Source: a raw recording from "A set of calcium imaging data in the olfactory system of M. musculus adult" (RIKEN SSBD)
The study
The authors use in vivo two-photon GCaMP imaging in adult mice to compare activity along the olfactory pathway during nasal airflow (natural breathing, artificial sniffing or continuous flow) and during odors at several dilutions.

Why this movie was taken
One recording of many, pairing an odor dilution with an airflow pattern; a companion uses periodic airflow, one artificial sniff per 0.6 s. Here, from file labels, it is valeraldehyde 1:100000 with continuous airflow; the odor itself may be pulsed. Signal is from mitral/tufted cells of the olfactory bulb (dendrites in glomeruli, inferred). GCaMP brightens when calcium rises; variant not recorded. Both panels show the same 509 x 24 µm strip (0.66 µm per pixel, enlarged 3x). Top: gray fluorescence. Bottom: dF/F against the mean of 41-46 s, 4 µm blur: black no change, red +30%, yellow +80%, white +150% or more, blue -25%, cyan -50%. 188 frames, 0.106 s apart, each the mean of 3 scans, cover 41.0-60.8 s of a 315 s recording. Stimulus times are not recorded; the first of six presentations is inferred at about 48 s from sampled trials of the series. No motion or bleaching correction; no breathing trace. It may be uneventful.

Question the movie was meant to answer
Does fluorescence change around the inferred odor time under continuous airflow, and if so where, when and in which direction?

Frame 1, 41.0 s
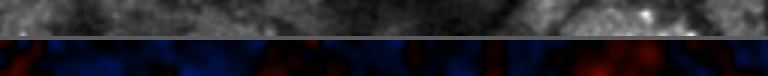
This strip crosses the olfactory bulb of a living mouse, where mitral and tufted cells carry GCaMP, so its fluorescence tracks their calcium. Each of these neurons typically sends one apical dendrite into a single glomerulus, where it branches among axons of sensory neurons that share one odorant receptor. From other work, odor binding drives those axons to release glutamate, and spikes and synaptic input then raise calcium in the tuft, while periglomerular and granule cells inhibit it. Sensory neurons also respond to airflow pressure, so sniffing alone can pace the bulb. Continuous flow should remove much of that rhythm, letting the experiment ask what dilute valeraldehyde does without it: excite some glomeruli, suppress others, or neither.

The tissue is now at rest, about 7 s before the inferred first odor. Rounded patches of brighter neuropil, probably glomerular tufts, are separated by darker gaps that may be vessels or less labelled tissue. The brightest patch holds a few intense spots, perhaps dendrites or small somata, and sits modestly above its own 41–46 s mean, while much of the strip lies slightly below. That mild unevenness suggests ongoing spontaneous activity, though noise or slight brain movement could produce it too, and one frame cannot decide.

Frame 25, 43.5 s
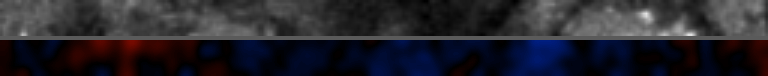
The mitral and tufted cells remain at baseline, with no glomerulus holding a raised or lowered calcium level. The slight elevation in the brightest patch, which I offered as possible spontaneous activity, was gone within about 0.4 s and did not return, so it now carries little weight.

The clearest fluctuation is in the patch at the end of the strip farthest from that bright one: it dips about 7% at 41.4 s, rises by roughly 12% on average (up to 20% locally) at 42.3 s, and is nearly back to its mean by 42.7 s. Tufts in one glomerulus share sensory input and are electrically coupled, so a brief joint rise is plausible. However, GCaMP signals often outlast such an interval, and small focus shifts or noise could also produce these reversals.

By 43.5 s, weak deviations of opposite sign sit in other patches. With no common rhythm evident, this sets the variability, about 5% or less on average within a patch, that an odor response must exceed and outlast.

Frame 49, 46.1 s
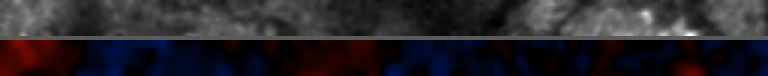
The mitral and tufted cells are still at baseline about 2 s before the inferred odor, but the tuft at the end farthest from the bright patch again fluctuates most. It falls about 7% below its mean at 45.2 and 45.7 s, then rises by roughly 10–15% (up to 20% locally) at 46.0–46.1 s, resembling its dip and rise near 42 s. Its small bright spot keeps its place, which argues against a large sideways shift, though not against a focus change. Spontaneous sensory input shared by sister cells is therefore a reasonable guess, and a later rise here alone should not be credited to valeraldehyde.

At 44.8 s a weak rise spans several glomeruli and the dark gaps between them, then breaks up. Such lack of glomerular boundaries suits a change in focus or background better than receptor-specific input, although shared airflow or brain-state drive remains possible. The dip beside the bright patch at 43.5 s also fades within about a second, so it was not lasting inhibition.

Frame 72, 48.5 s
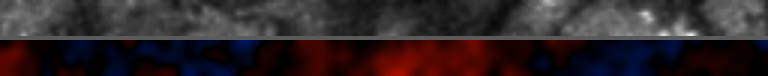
A calcium rise may be starting in mitral/tufted processes in the middle of the strip, about when odor is expected. This dim stretch, including a faint small patch, stays within its resting flicker through 48.4 s, at most about 3% up, and only in the last frame, at 48.5 s, is it about 9% up on average and up to 17% locally, across some 75 µm, about the width of a glomerulus. If valeraldehyde is arriving, sensory axons carrying a matching receptor could be releasing glutamate onto a tuft here. The rise is about four times this stretch's usual flicker, but a single frame cannot show a trend, and light from an out-of-focus glomerulus could contribute. Because the detector's offset was not removed, the dim baseline would make such a change look smaller than it is, though also noisier. Persistence is the test.

The brightest patch does not join in and sits slightly below its mean, which argues against a uniform brightening of the strip; its dip is too weak to call inhibition. The far-end tuft falls about 6% at 47.4–47.6 s and rises weakly at 48.5 s, repeating its pre-odor fluctuations, so I would not credit that rise to odor.

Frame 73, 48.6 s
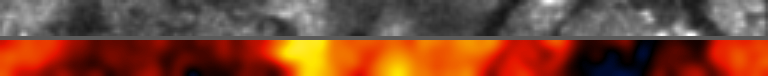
Mitral/tufted cells across several glomeruli are now raising their calcium together, far beyond their flicker before odor, which rarely passed 15%. The suspected middle response jumps within 0.1 s from about 10% to roughly 50–70%, with one peak on its faint small patch. The largest rise, about 70–90%, is in the adjoining patch toward the far end, so the response is not confined to the single glomerulus-width region I described.

Near-synchronous glutamate release from sensory axons reached by valeraldehyde is the likely drive, with spiking adding calcium. Both ends of the strip also rise by about 35–40%; the far-end tuft now exceeds its earlier flicker and has company. The brightest patch stays near or slightly below baseline, suggesting its input is poorly matched to this odor or offset by inhibition.

Elevation also covers dark gaps, probably from out-of-focus processes. A focus shift or airflow change remains possible, so persistence still matters.

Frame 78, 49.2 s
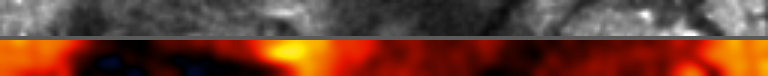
The mitral/tufted cells complete a synchronous calcium burst, peaking near 48.8 s and then decaying at different rates along the strip. The adjoining patch and the tissue beyond the brightest patch exceed 150%, and the far-end tuft reaches about 100%. All three remain clearly raised at 49.2 s, whereas the dim middle falls from about 80–100% to near 20%. Structures keep their positions and the strong responses keep their borders, favoring glomerulus-specific input over a focus shift.

Sensory axons probably fired a brief volley to valeraldehyde, although an airflow change could also have driven them. The fast decline suggests that input waned, perhaps helped by periglomerular and granule-cell inhibition; the slower patches may have stronger input or lingering calcium. The middle's diffuse signal, which I read as a glomerular response, may be largely out-of-focus processes over a dim baseline.

I also called the brightest patch unresponsive too early: it rises weakly, and a few intense spots reach roughly 40–80%, suggesting that individual dendrites or somata joined in.

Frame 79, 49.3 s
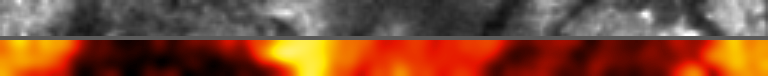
The mitral/tufted cells are driven again before the first burst has fully decayed. Calcium in the dim middle jumps within 0.1 s from roughly 15–20% to about 35–45% above baseline. The adjoining patch, still strongly raised, brightens over a wider area, and the far-end tuft also gains somewhat. Sensory axons probably released a second volley of glutamate, adding calcium to what remained from the first.

The two rapid rises begin about 0.64 s apart. Residual breathing, uneven flow or pulsed odor delivery could pace them, even under nominally continuous airflow, but one interval does not establish a rhythm. The cells showed no common rhythm of this period before the first burst, which makes breathing or flow that modulates them at all times less likely than a paced odor supply. The brightest patch stays only weakly raised and the stretch beside the far-end tuft near baseline, so the second drive is also selective. The middle's broad rise still suits out-of-focus processes.

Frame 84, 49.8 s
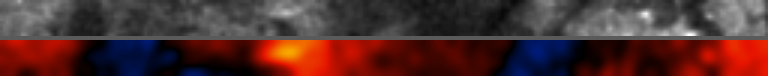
The mitral/tufted cells complete a second synchronous burst, peaking at 49.4–49.5 s, about 0.65 s after the first. The adjoining patch again exceeds 150%, the tissue beyond the brightest patch passes 100%, and the far-end tuft reaches about 80%. This repeated ranking suggests stable differences in sensory drive or inhibition among glomeruli. The spacing makes pulsed input, from residual breathing or uneven flow, more plausible, though two bursts cannot identify the pacemaker.

By 49.8 s the middle has fallen from roughly 70% to about 10%, while the adjoining patch keeps around 60%. Input has probably paused, letting calcium clear.

The small tuft between the dark gaps beside the brightest patch rises to about 40%, then falls below its mean at 49.8 s, as does the stretch next to the far-end tuft. Periglomerular or granule-cell inhibition could suppress their resting activity, but these dips are slight, one spills into a gap, and focus or background changes remain possible. The brightest patch barely follows either phase.

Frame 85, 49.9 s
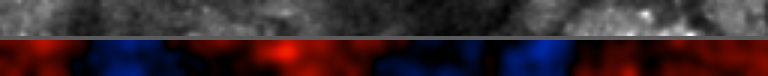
The mitral/tufted cells keep losing calcium after the second burst, and no third burst has begun. The core of the adjoining patch halves, from about 60% to 30%, and the tissue beyond the brightest patch falls from about 30% to near 10% within 0.1 s. Sensory axons have probably paused their glutamate release while the cells clear calcium. Such a halving in a single frame is quick even for a fast GCaMP, so the decay may already overlap an opposing fall in resting activity, although a focus or background change could also add to it.

The small tuft beside the brightest patch is about 10% below its mean and the stretch next to the far-end tuft about 5% below. This persistence makes inhibition by periglomerular or granule cells a little more plausible, but the middle has also fully returned to baseline, so a shared loss of out-of-focus light could contribute.

If the drive repeats at about 0.65 s, the next rise should begin at 49.9–50.0 s, a direct test of paced input.

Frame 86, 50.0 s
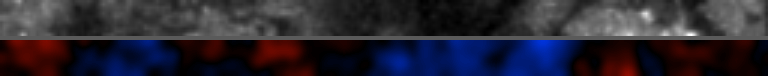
The mitral/tufted cells have nearly finished clearing the calcium from the second burst, and no third burst has started. The adjoining patch, which led both bursts, falls from about 30% to at most 15–20% above its mean and shrinks to a small core, the far-end tuft keeps a weak rise of about 7%, and the tissue beyond the brightest patch is close to baseline. Sensory input has probably stayed low. The rise I predicted at 49.9–50.0 s has not appeared, but a delay of a few tenths of a second would still fit loosely paced input.

The middle now drops to about 7% below its mean, and up to 13% locally, joining the small tuft, now about 14% down, in one continuous stretch that crosses the dark gaps. That spread weakens the case for inhibition confined to one glomerulus. Broader granule-cell inhibition of out-of-focus processes is possible, but so is a focus or background change. A small rise within the brightest patch is no larger than earlier flicker.

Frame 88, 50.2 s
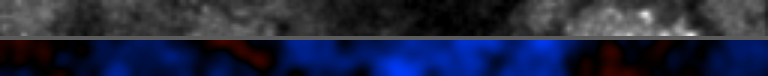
The mitral/tufted cells pass from clearing calcium to a widespread undershoot, and even glomeruli that led the bursts now dip. The adjoining patch loses its raised core within 0.2 s and averages about 8% below its mean, up to 14% down on its middle-facing side, while only a thin rise of about 10% remains along the groove on its other side. The tissue beyond the brightest patch slips from slightly raised to a similar deficit, and the far-end tuft nears baseline. The middle deepens to about 13% below, and over 20% in places.

Sensory input has probably stayed low while periglomerular and granule-cell inhibition, or an after-burst fall in the cells' own excitability, suppresses the resting activity included in the baseline. The brightest patch, which barely joined the bursts, stays near its mean, arguing against uniform dimming. The dip crosses dark gaps, so out-of-focus background contributes, but a companion recording of this strip under periodic sniffs shows a dip in the middle at the same stage, which makes a chance focus drift less likely.

No third burst has begun about 0.9 s after the second started, so strict 0.65 s pacing now looks unlikely; slower or irregular input remains possible.

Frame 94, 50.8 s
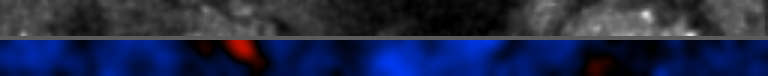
The mitral/tufted cells stay in the undershoot for the whole 0.6 s, and no third burst begins, now about 1.5 s after the second started. Sensory drive has probably remained low. The middle holds at about 15–17% below its mean, outlasting earlier flicker, so sustained inhibition or reduced spontaneous firing is more plausible; the uncorrected detector offset would make the true fractional fall larger. Its spread across dark gaps still allows some change in focus or background. The far-end tuft, the last to fall, goes from weakly raised at 50.3 s to about 12% below by 50.8 s, somewhat deeper than its dips before odor. The brightest patch remains near its mean.

One cell-sized body does the opposite. A small oval about 15 µm across, beside the dark groove at the edge of the adjoining patch, climbs steadily to about 20–25% while its neighbors dip. Clearing calcium should fade, not grow, and the tissue around the body keeps its place, so a tissue shift is unlikely. It is probably a soma or thick dendrite, perhaps a tufted cell at the glomerular edge, that becomes active once the bursts end. Neurons around glomeruli that rise when an odor stops are known from mice (PMC3578271), but without odor times this one cannot be called an offset cell.

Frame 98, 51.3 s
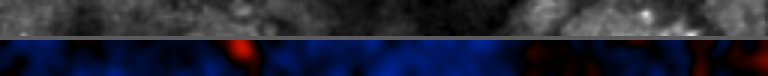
The mitral/tufted cells are starting to come out of the undershoot, and they recover unevenly. The far-end tuft goes from about 12% below its mean to about 5% below. The tissue beyond the brightest patch passes from a deficit of about 8% to slightly raised, reaching about 10% at its outer edge by 51.3 s, and the small tuft beside the brightest patch returns to about its mean. The middle lags, easing mainly in the last frame and still about 9% down. Inhibition from periglomerular and granule cells is probably fading, letting resting activity return, although a slow focus or background drift reversing itself could look similar.

These gains are no larger than the pre-odor flicker, so the outer-edge rise is not yet a third burst, about 2 s after the second began.

The soma-sized body at the edge of the adjoining patch slows its climb and holds near 25%. Its outline and the groove beside it stay in place, so continuing activity in that one cell or dendrite explains it better than a tissue shift.

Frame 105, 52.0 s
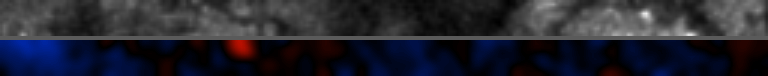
The mitral/tufted cells in the middle finish leaving the undershoot. Their signal climbs unevenly from about 9% below its mean to about 3% below by 52.0 s, roughly 2 s after it first dipped. Fading inhibition and returning spontaneous input probably explain this, though a slow focus or background change reversing itself could look the same.

The far-end tuft diverges, falling again from 51.6 s and staying about 10% down. Its small bright spot keeps its place, so a large sideways shift is unlikely. A local drop in sensory drive or renewed inhibition is possible, but this tuft also dipped before odor. Its recovery at 51.3 s was therefore only temporary.

The outer-edge rise fades and returns only as flicker, and the brightest patch's weak rise at 51.6 s lasts one frame. No third burst has begun. The soma-sized body at the edge of the adjoining patch peaks near 30–35% at 51.5–51.6 s, then eases to about 25%. A slow rise and partial fall in one fixed place suits changing activity in a single cell.

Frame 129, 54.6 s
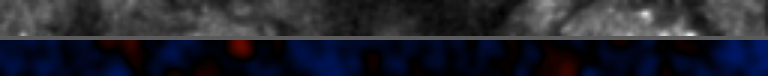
The mitral/tufted cells have settled into resting fluctuations, and no third burst appears, now about 5 s after the second began. The two bursts therefore stand alone as a brief response near the expected odor time. Sensory drive has probably ended or adapted to a level too weak to recruit these tufts, and the movie cannot show whether valeraldehyde is still present.

The far-end tuft is near its mean at 52.3–52.4 s, dips about 10% at 52.7 and 53.3 s, recovers at 53.7 s and then falls again. The low signal I linked to possible renewed inhibition at 52.0 s is better read as its usual flicker. The middle falls about 8% at 53.7 s but largely recovers by 54.1 s, unlike its sustained undershoot after the bursts. The brightest patch's weak rises along one edge are also brief.

The soma-sized body at the edge of the adjoining patch waxes and wanes: it falls to about 10% by 52.6 s, climbs again to about 30% at 53.8–54.1 s and drops to about 13% by 54.6 s. Its surroundings do not follow, so repeated bouts of activity in one cell or dendrite explain it better than a lasting tissue shift.

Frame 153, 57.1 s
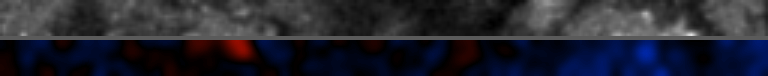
The mitral/tufted cells remain at rest, with no sign of a third burst almost 8 s after the second began, so sensory drive has probably stayed too weak or too poorly synchronized to recruit these tufts. The far-end tuft dips about 11% at 55.0 s and stays mostly 5–10% low from 55.9 s, reaching about 14% down at 56.8 s, before recovering by 57.1 s, which continues its earlier flicker.

The brightest patch, which barely followed the odor-time bursts, rises by roughly 5% on average at 55.8–55.9 s, up to about 15% in its strongest part. Brief spontaneous input shared by sister cells is possible, but the rise is little more than its resting flicker. It is nearly gone by 56.1 s, and the patch sits about 7% below its mean at 57.1 s along with neighboring tissue, so small focus changes could explain both.

The soma-sized body at the edge of the adjoining patch stays near 10% until 55.4 s, then rises again to about 15–20% and holds there. This renewed rise in a fixed outline continues to favor activity in one cell or dendrite over a lasting tissue shift.

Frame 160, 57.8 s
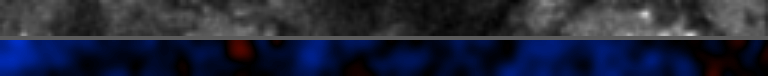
The mitral/tufted cells stay at rest, and no third burst begins about 8.5 s after the second started. The clearest change is again in the far-end tuft: it is near its mean at 57.3 s, drops about 8% below by 57.5 s and reaches about 12% down at 57.8 s. Its small bright spot keeps its place, so a large sideways shift is unlikely. A lull in spontaneous sensory input shared by sister cells could lower their calcium, but the dip is no deeper than this tuft's earlier flicker.

The brightest patch stays about 5–8% below its mean for most of the interval, as do several neighbors and dark gaps. So mild and widespread a deficit suits slow focus drift or bleaching better than receptor-specific inhibition, although lower overall activity is possible.

The soma-sized body at the edge of the adjoining patch fades from about 20% at 57.3 s to about 10% in the last two frames. Calcium may be falling as its activity wanes, though two frames cannot show whether that will last.

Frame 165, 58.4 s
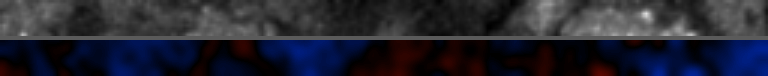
The mitral/tufted cells remain at rest. The middle is near or slightly below its mean until 58.2 s, then shows a faint rise, about 2% on average and up to 8% in places, at 58.3–58.4 s. This is within its resting flicker and far weaker than the step that preceded the first burst. The leading adjoining patch does not join: it stays about 7–8% down, and the tissue beyond the brightest patch slips to a similar deficit. Spontaneous input or out-of-focus light explains the middle as well as returning sensory drive.

The far-end tuft climbs from about 12% down to near its mean by 58.2 s, its usual flicker. The mild, widespread deficit also largely lifts within 0.4 s, so bleaching, which I had suggested, cannot be its main cause; a brief focus change or shared lull in activity fits better.

The soma-sized body at the edge of the adjoining patch keeps only a rise of about 5–10%, so its fading continues. A gradual decline without any movement of the groove fits calcium falling as one cell goes quiet.

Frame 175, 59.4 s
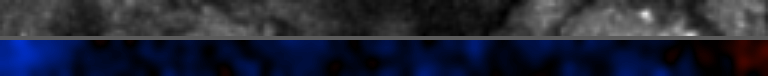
The mitral/tufted cells remain at rest almost 10 s after the second burst began, and the middle's faint rise proves to be flicker. It is gone by 58.6 s, and only faint patches return there, so returning sensory drive is unlikely.

The mild, widespread deficit comes back at 58.6 s and largely persists at about 3–5%, crossing glomeruli and gaps. Focus drift or some bleaching suits that spread, though reduced activity remains possible. At 59.4 s the far-end tuft drops about 14% while the tissue beyond the brightest patch, lately 5–10% down, rises just above its mean. These could be independent fluctuations in spontaneous input, but the tuft's small spot also dims and shrinks at the strip's edge, so slight movement or tilt may contribute.

The soma-sized body at the edge of the adjoining patch reaches its mean by 58.6 s and stays there, about 8 s after it first brightened. The return to its starting level in an unchanged place fits the end of a slow bout of activity in one cell or dendrite.

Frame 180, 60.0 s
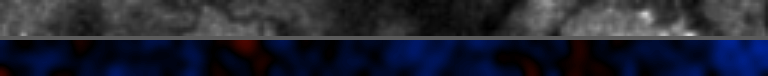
The mitral/tufted cells remain at rest, with no third burst more than 10 s after the second began, so sensory drive has probably stayed too weak or unsynchronized to recruit these tufts.

The two ends of the strip swap states. The far-end tuft recovers from about 14% down to near its mean, gradually over 0.6 s, while the tissue beyond the brightest patch loses its slight rise and sits about 10% down from 59.8 s. Independent changes in spontaneous input could do this. The far-end spot also brightens again as its tuft recovers, so a slight, reversible movement or tilt remains a good alternative. The mild deficit elsewhere persists across glomeruli and gaps, which still suits focus drift or bleaching better than local inhibition.

The soma-sized body at the edge of the adjoining patch only just begins to brighten again, reaching about 5–10% at 60.0 s. This is barely above its flicker, so renewed activity in that cell is only a possibility.

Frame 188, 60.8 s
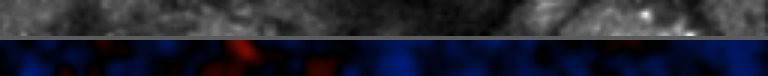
The mitral/tufted cells end the movie at rest, with no third burst about 11.5 s after the second began. A mild deficit deepens to about 5% across most of the strip, gaps included, at 60.3–60.4 s and partly lifts by 60.7–60.8 s. Such a spread again suits focus change or a shared lull better than local inhibition, and its reversal argues against bleaching as the main cause. The far-end tuft dips about 11% at 60.4 s and mostly recovers, its usual flicker. The tissue beyond the brightest patch stays about 10% low until easing slightly at 60.8 s.

The soma-sized body at the edge of the adjoining patch climbs back to about 15% even as its surroundings dip, so one intermittently active cell or dendrite is the likeliest source.

Overall, two selective bursts near 48.8 and 49.5 s, followed by a weak undershoot and the slow activation of that one body, are the only clear responses. Valeraldehyde probably drove them: in a companion recording of this strip the same patches burst at nearly the same time, while the periodic sniffs before odor moved them only slightly. Without stimulus times or an odor-free trial, however, an airflow change at delivery is not excluded.

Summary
Mitral and tufted cells receive glutamate from olfactory sensory axons in glomeruli, while periglomerular and granule cells inhibit them; GCaMP reports the resulting calcium. From 41 to about 48.4 s the cells rested, with brief flicker of up to about 13% on average in a patch, largest in the far-end tuft. A first rise of about 9% in the dim middle at 48.5 s was followed by two synchronous bursts, peaking near 48.8 and 49.5 s. The patch adjoining the middle reached the 150% display limit both times. The tissue beyond the brightest patch and the far-end tuft also rose strongly, whereas the brightest patch rose only weakly. Sensory axons probably delivered two volleys of glutamate. Calcium then fell quickly, and from about 50.0 s several regions dipped about 10–17% below their means, the middle nearly recovering by 52.0 s. Inhibition or reduced resting activity could explain this, with some contribution from out-of-focus background. Meanwhile one soma-sized body at the adjoining patch's edge brightened by about 25–35%, waxed and waned, and returned to its mean by 58.6 s, rising weakly again at the end. From 52 to 60.8 s the other cells showed only flicker and a mild, widespread deficit of a few percent, and no third burst.

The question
The movie answers this partly. Fluorescence clearly changes near the inferred odor time: it rises from 48.5–48.6 s, peaks near 48.8 s and again near 49.5 s, and is almost back to baseline by 50.0 s. The 49.2 s frame shows where: most strongly in the adjoining patch, beyond the brightest patch and in the far-end tuft, with little change in the brightest patch. The 41.0 s frame shows the weak baseline. A smaller decrease follows, about 17% in the middle at 50.5 s, where the uncorrected detector offset probably hides part of it. A companion recording of the same strip under periodic sniffs shows two bursts in the same patches about 0.1 s later, and a similar dip. Its sniffs before odor changed the leading patch by only about 10%, so airflow pulses of that kind do not explain the bursts. This supports valeraldehyde as the cause, but each movie holds one inferred presentation, with no stimulus times and no odor-free trial.

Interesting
1. The response came as two bursts about 0.62 s apart, despite nominally continuous airflow. The companion's sniffs are 0.6 s apart and its bursts similarly spaced, whereas here no common rhythm of that period precedes the bursts. Pulsed odor delivery is therefore a better guess than ongoing breathing or uneven flow. I am confident of two bursts, not of the pacemaker. Recording respiration, nasal pressure and odor concentration, with clean-air trials, would test this.

2. Several regions undershot after the bursts while the brightest patch stayed near its mean. Lateral or granule-cell inhibition, or reduced intrinsic excitability, could produce this. Confidence is moderate that the dip in the middle follows the response, since it recurs in the companion recording, but low for its mechanism, because it spreads across gaps. A calcium-independent reference fluorophore, then local GABA-receptor block, would separate inhibition from artifact.

3. A soma-sized body, about 15 µm across, at the adjoining patch's edge brightened as its surroundings dipped, and stayed raised from about 50.5 to 58.4 s. The tissue around it does not measurably shift, and the same body brightens after the bursts in the companion recording, so a cell or dendrite with a delayed, slow response is likelier than movement. Neurons around glomeruli that respond to odor offset are known (PMC3578271). Confidence is moderate for activity and low for cell type. Varying odor duration, with sparse labelling, could tell a delayed response from an offset response.

